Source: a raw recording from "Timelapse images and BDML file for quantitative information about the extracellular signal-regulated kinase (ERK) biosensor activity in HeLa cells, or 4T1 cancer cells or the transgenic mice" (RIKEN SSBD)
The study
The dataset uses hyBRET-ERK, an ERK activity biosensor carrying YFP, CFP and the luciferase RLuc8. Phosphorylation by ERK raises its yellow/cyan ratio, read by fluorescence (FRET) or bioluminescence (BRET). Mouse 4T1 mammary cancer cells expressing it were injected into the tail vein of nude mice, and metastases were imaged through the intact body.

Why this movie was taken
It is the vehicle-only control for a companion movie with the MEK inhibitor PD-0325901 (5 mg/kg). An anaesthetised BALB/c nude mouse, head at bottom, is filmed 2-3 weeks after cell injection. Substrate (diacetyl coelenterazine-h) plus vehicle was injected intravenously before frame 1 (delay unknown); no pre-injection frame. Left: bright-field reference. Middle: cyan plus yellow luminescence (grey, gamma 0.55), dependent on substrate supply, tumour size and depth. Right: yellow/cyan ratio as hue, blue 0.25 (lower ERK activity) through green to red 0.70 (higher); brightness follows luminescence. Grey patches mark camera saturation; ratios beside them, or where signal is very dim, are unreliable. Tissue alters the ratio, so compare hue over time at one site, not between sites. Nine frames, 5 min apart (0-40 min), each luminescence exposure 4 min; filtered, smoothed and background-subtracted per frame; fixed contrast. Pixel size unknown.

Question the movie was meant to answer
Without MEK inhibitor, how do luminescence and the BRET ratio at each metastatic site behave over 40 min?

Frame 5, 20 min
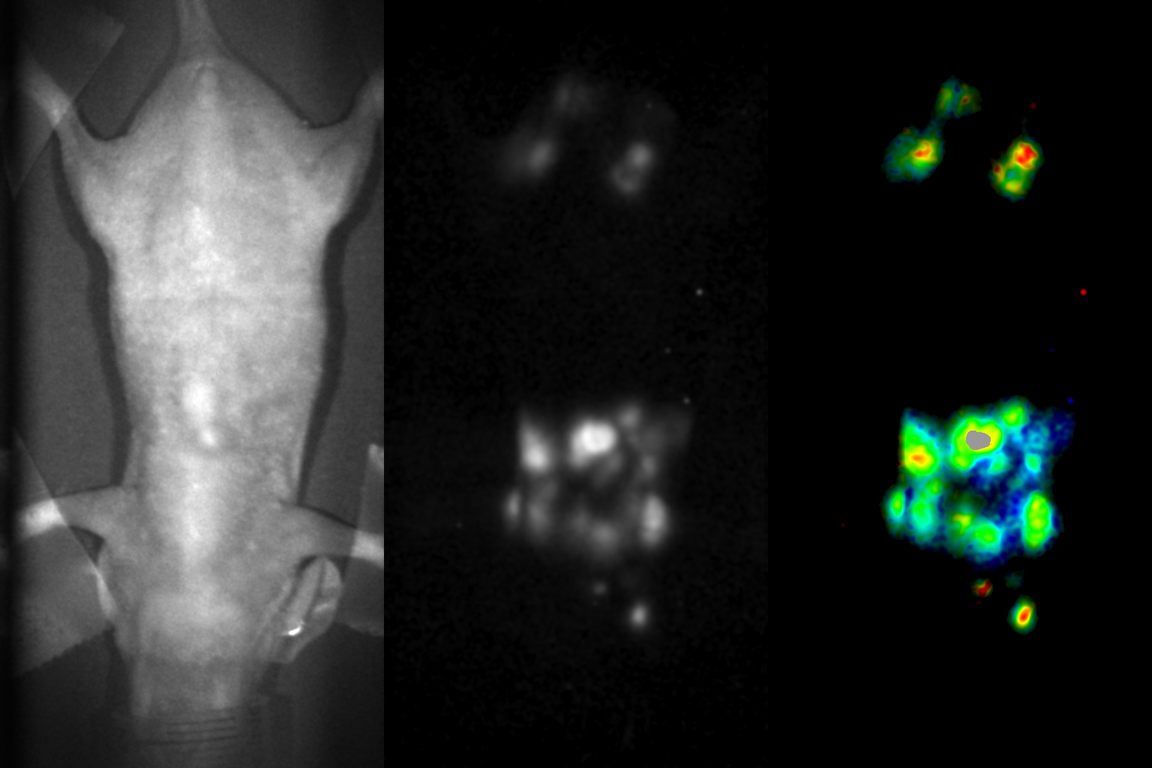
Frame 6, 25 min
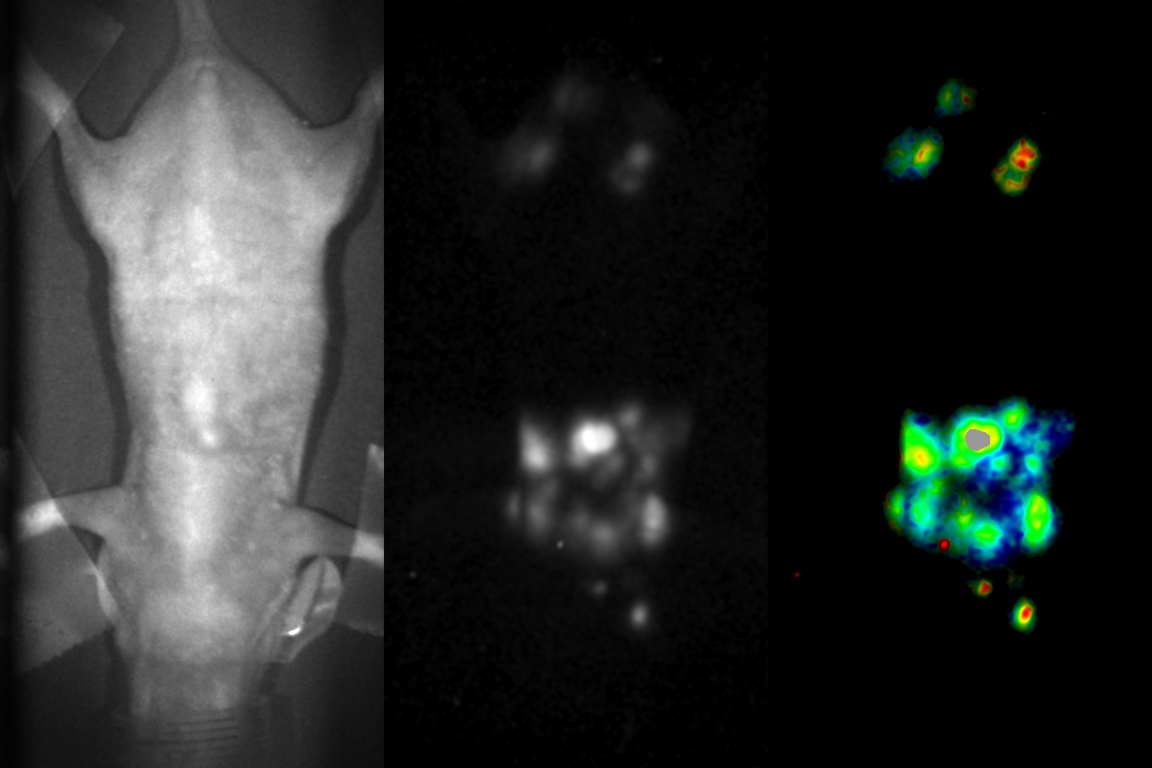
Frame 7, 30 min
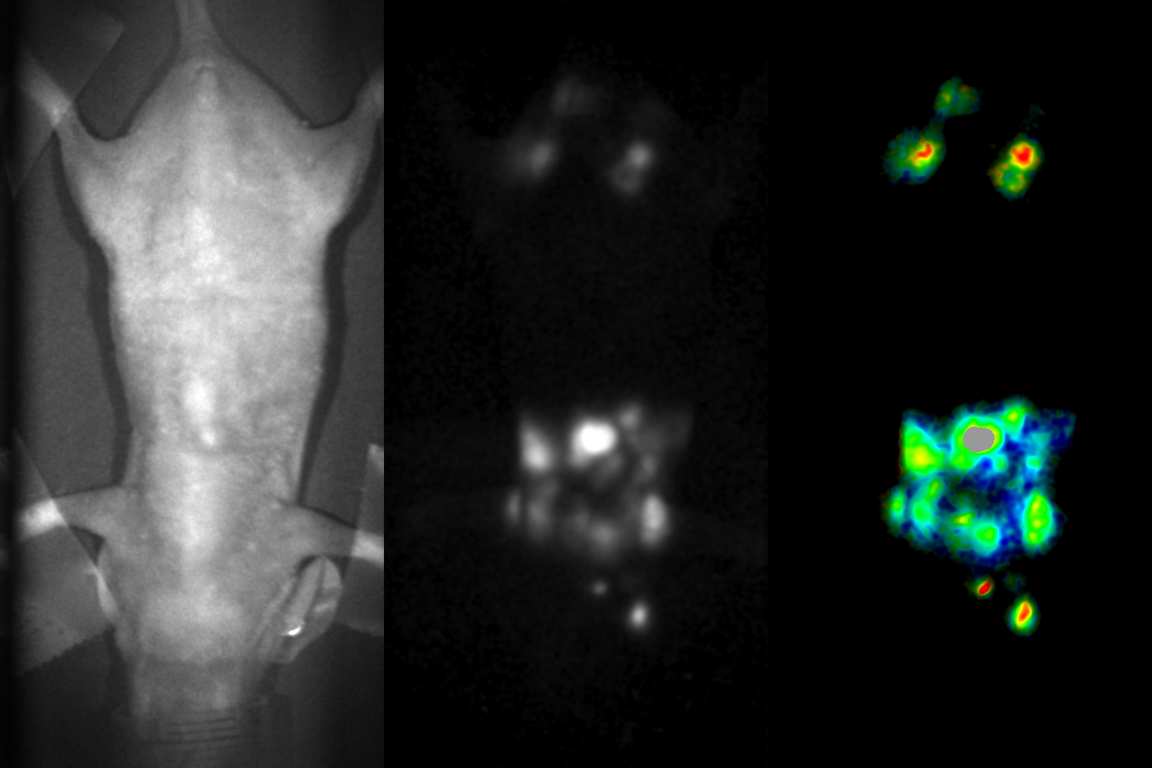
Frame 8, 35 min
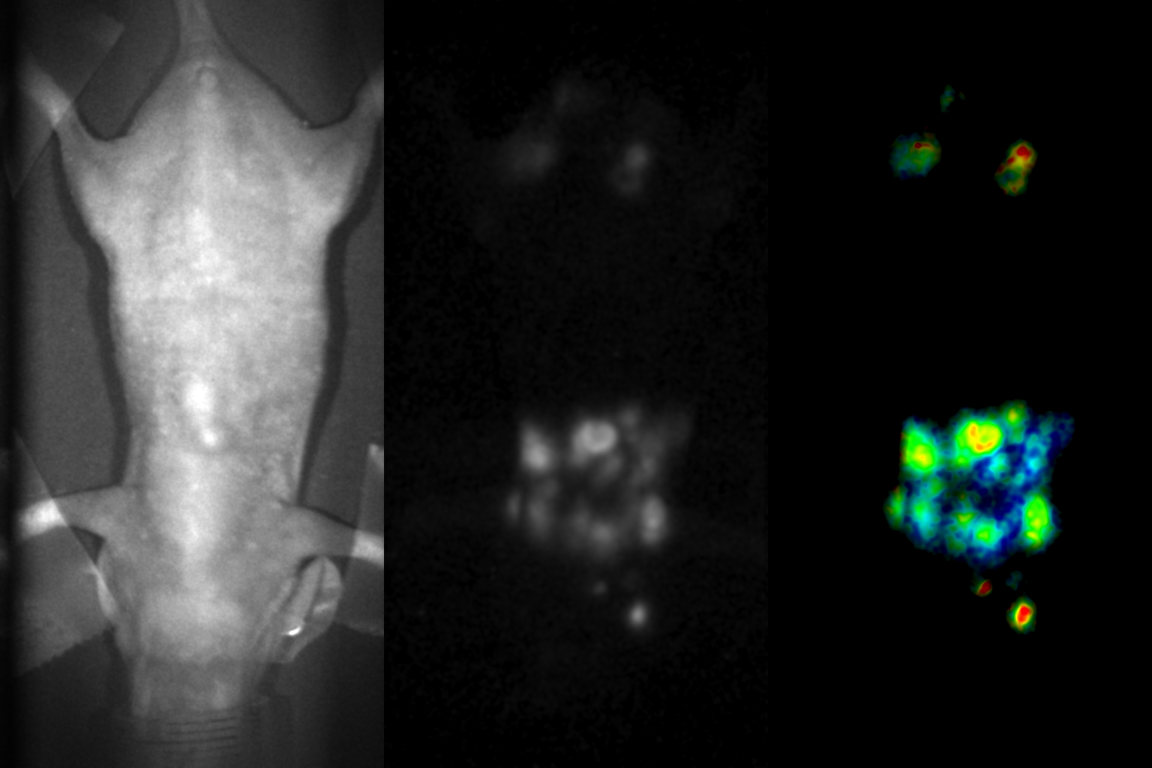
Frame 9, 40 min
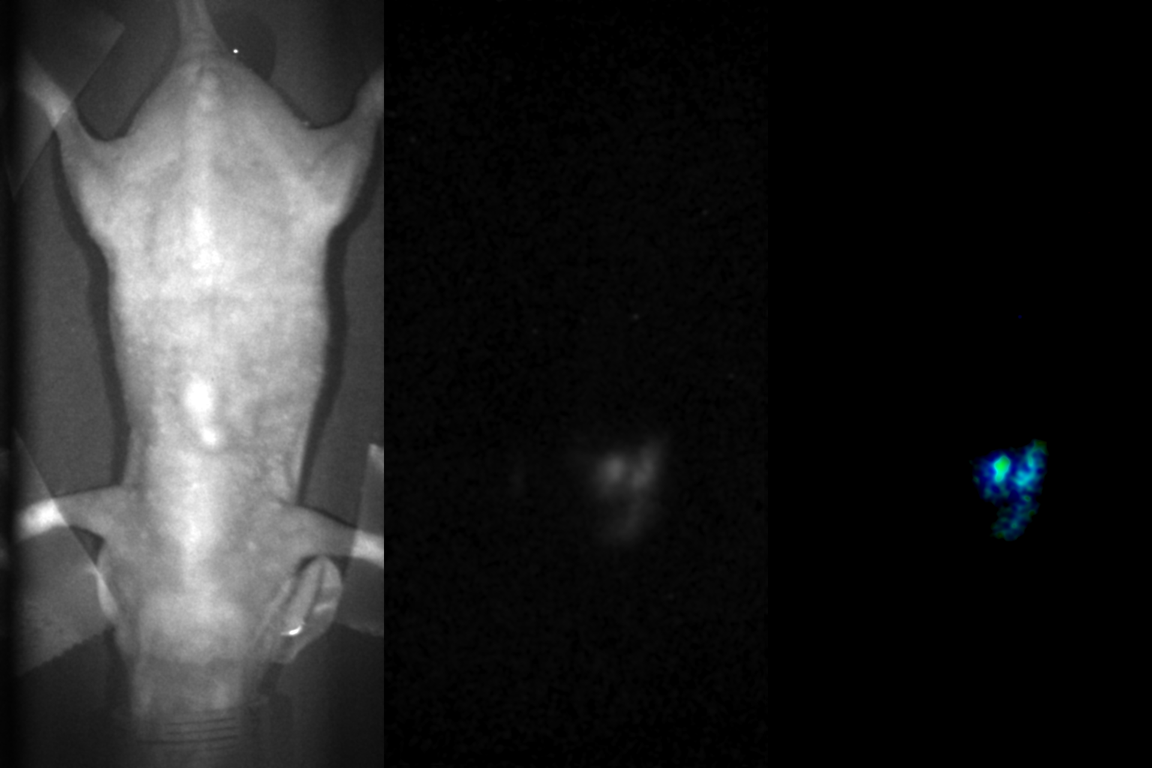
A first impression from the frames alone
Light is lost at almost every colony between 35 and 40 min, with sparing in one chest territory. Seen: the pelvic foci, neck focus and brightest central and lateral chest colonies go almost dark, while a patch just headward and to one side of the central colony stays lit. Known: RLuc8 needs both substrate and oxygen, and light from unrelated sites should not end together through local depletion. Inference: a body-wide loss of oxygen or circulation is plausible, with residual lung air sustaining the spared patch. Losing bright foci while weaker ones persist argues against a simple exposure or shutter fault. If this is right, the control ends with the animal's physiological failure and not with a MEK/ERK event.

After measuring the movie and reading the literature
Control mouse's tumours go dark; possible collapse
In one untreated control mouse, 17 of 19 measured tumour spots lose at least 80% of their remaining light in the last 5-minute step while two spots in the chest stay lit, and a pool of fluid appears beside the tail; this looks like death or collapse cutting off oxygen, but heartbeat, breathing and oxygen were not recorded.

The cause is untested: no heartbeat, breathing or oxygen record, log or raw frame is available, and air and substrate cannot be re-supplied. What follows separates what is seen from what is inferred.

Seen. The loss is real. In the last step, 17 of 19 measured foci keep at most 10.5% of their light in fixed circles, or at most 19% when each may move 10 pixels; two chest foci keep 60-68% and 97-103%. The survivors lie headward and to image right of the central colony, in a patch holding almost all detectable light. Contrary to the first reader, failure starts in the 35-min frame: total light is already down 44%, with the 19 foci keeping 32-86%.

The projection and processing do not explain it. A shorter exposure would scale foci alike. A background constant large enough to erase the neck or central colony would also erase the dimmer surviving spot, which is unchanged at 0.114 and 0.121. Four-minute averaging blurs when each site failed, and a local fault in the raw data cannot be excluded. In the companion mouse 23 of 25 peaks stay within 15% over the same step, and its only large loss is a speck outside the body.

The bright-field panel adds a clue the first reader missed: a fluid pool with a glint beside the tail base, only in frame 9. I infer urine. Two further signs I first favoured are weak. Body brightening looked like pallor, but the living companion brightens more in one step (5.7 against 5.0). A 3-6 pixel headward shift of the chest pattern rests on few foci.

Inferred. Near-simultaneous loss in pelvis, chest and neck, with voiding, is best explained by circulatory or respiratory collapse, probably death: about 75%. Voiding can occur without it. Oxygen shortage is the likelier proximate cause given collapse, about 70%, because a published nude mouse lost its tumour luciferase light in hypoxia, and a dead mouse regained it when air was injected. That enzyme was firefly luciferase, which also needs ATP; substrate failure cannot be excluded here.

Residual lung air feeding the spared patch is only a possibility, about 30-35%. Most other chest foci went dark, and trapped substrate or oxygenated blood would look the same. At two spared spots the yellow/cyan ratio is flat, so nothing points to ERK there; it cannot be read elsewhere.

The record says only that the vehicle's last frame is very dim. The passages read in the source paper report a marginal ratio change and not this loss; Figure 5e might show it. The nearest opened paper is PMC3723249. What remains new is the two-focus sparing, in one mouse. Practically, frames 8 and 9 should not serve as control data without the experiment log.

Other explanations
1. Camera, shutter or shortened exposure. Would scale sites alike; 9/8 ranges from 0.003 to 1.03, and noise and specks persist. About 3%.
2. Per-frame background over-subtraction. A constant large enough to remove lateral chest (0.383 lost), central (0.331) or neck (0.257) would also erase the spared focus, which is 0.114 in frame 8 and 0.121 in frame 9. Median filtering and smoothing cannot do it either. A local fault in raw data cannot be checked. About 2%.
3. Ordinary substrate decay (half-life about 9 min in subcutaneous tumours). For: gradual decline in frames 1-6. Against: abrupt, after a rise at frame 7, and absent in the companion. About 5%.
4. Flow failure with substrate exhaustion as the main cause. Same collapse, different proximate cause; trapped substrate in the patch would look the same. About 20%.
5. Lighter anaesthesia, voiding or posture change without collapse. For: fluid and local pelvic skin change. Against: whole-body bright-field shift <=0.05 px, and no evident reason for 17 of 19 foci to lose light. About 10%.
6. MEK/ERK event. Total light is lost, and the ratio is flat at the two measurable spots; it cannot be read at the dark foci. About 1%.

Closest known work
Nearest: PMC3723249 (opened). Nude mouse with a luciferase thigh xenograft; systemic hypoxia abolished light, a post-mortem mouse gave none, air injected into the tumour restored it, and a tourniquet dimmed light reversibly. Same: acute oxygen/flow loss darkens tumours. Differs: firefly luciferase, deliberate hypoxia, single tumour. Left as new: unplanned loss across 17 of 19 sites with 2 of 19 chest foci still lit.
PMC5997707 (opened in part): source paper; reports ratios.
PMC12221400 (opened in passages): review of GeNL bioluminescence as a brain oxygen sensor; no collapse or metastases.
PMC6067836 and PMC3469486 (opened in passages): infection imaging; no matching sparing in passages read.
PMC4514857 (not opened; abstract): anaesthesia affects bioluminescent flux.

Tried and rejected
- Uniform exposure loss and constant over-subtraction: rejected.
- Displacement as the cause: 17 of 19 foci still lose >=80% with a 10-px search. The raw 32-px shift in a check reflects different surviving foci.
- Pallor as a sign of death: demoted; companion brightens +5.7 at 1->2 and +3.2 at 4->5 while still luminous.
- Headward chest shift as proof of stopped breathing: demoted; few foci, lower correlation, 1-2 px already at frame 8.
- General bright-field motion: not specific; belly motion is as large earlier and in the companion.
- Uneven step as unique: step 1->2 is more uneven (0.50 vs 0.44).
- Surge at frame 7 before failure: 1.3-2.1x at pelvis and neck, 1.06-1.28 at most chest foci with one at 1.53; rho -0.71 with 8/7, but the shared frame-7 term biases this and the companion also rises at frame 7 (1.05-1.41). Likewise rho 0.60 between 8/7 and 9/8 shares frame 8. Neither is used.
- ERK change: no shift at two spared spots.

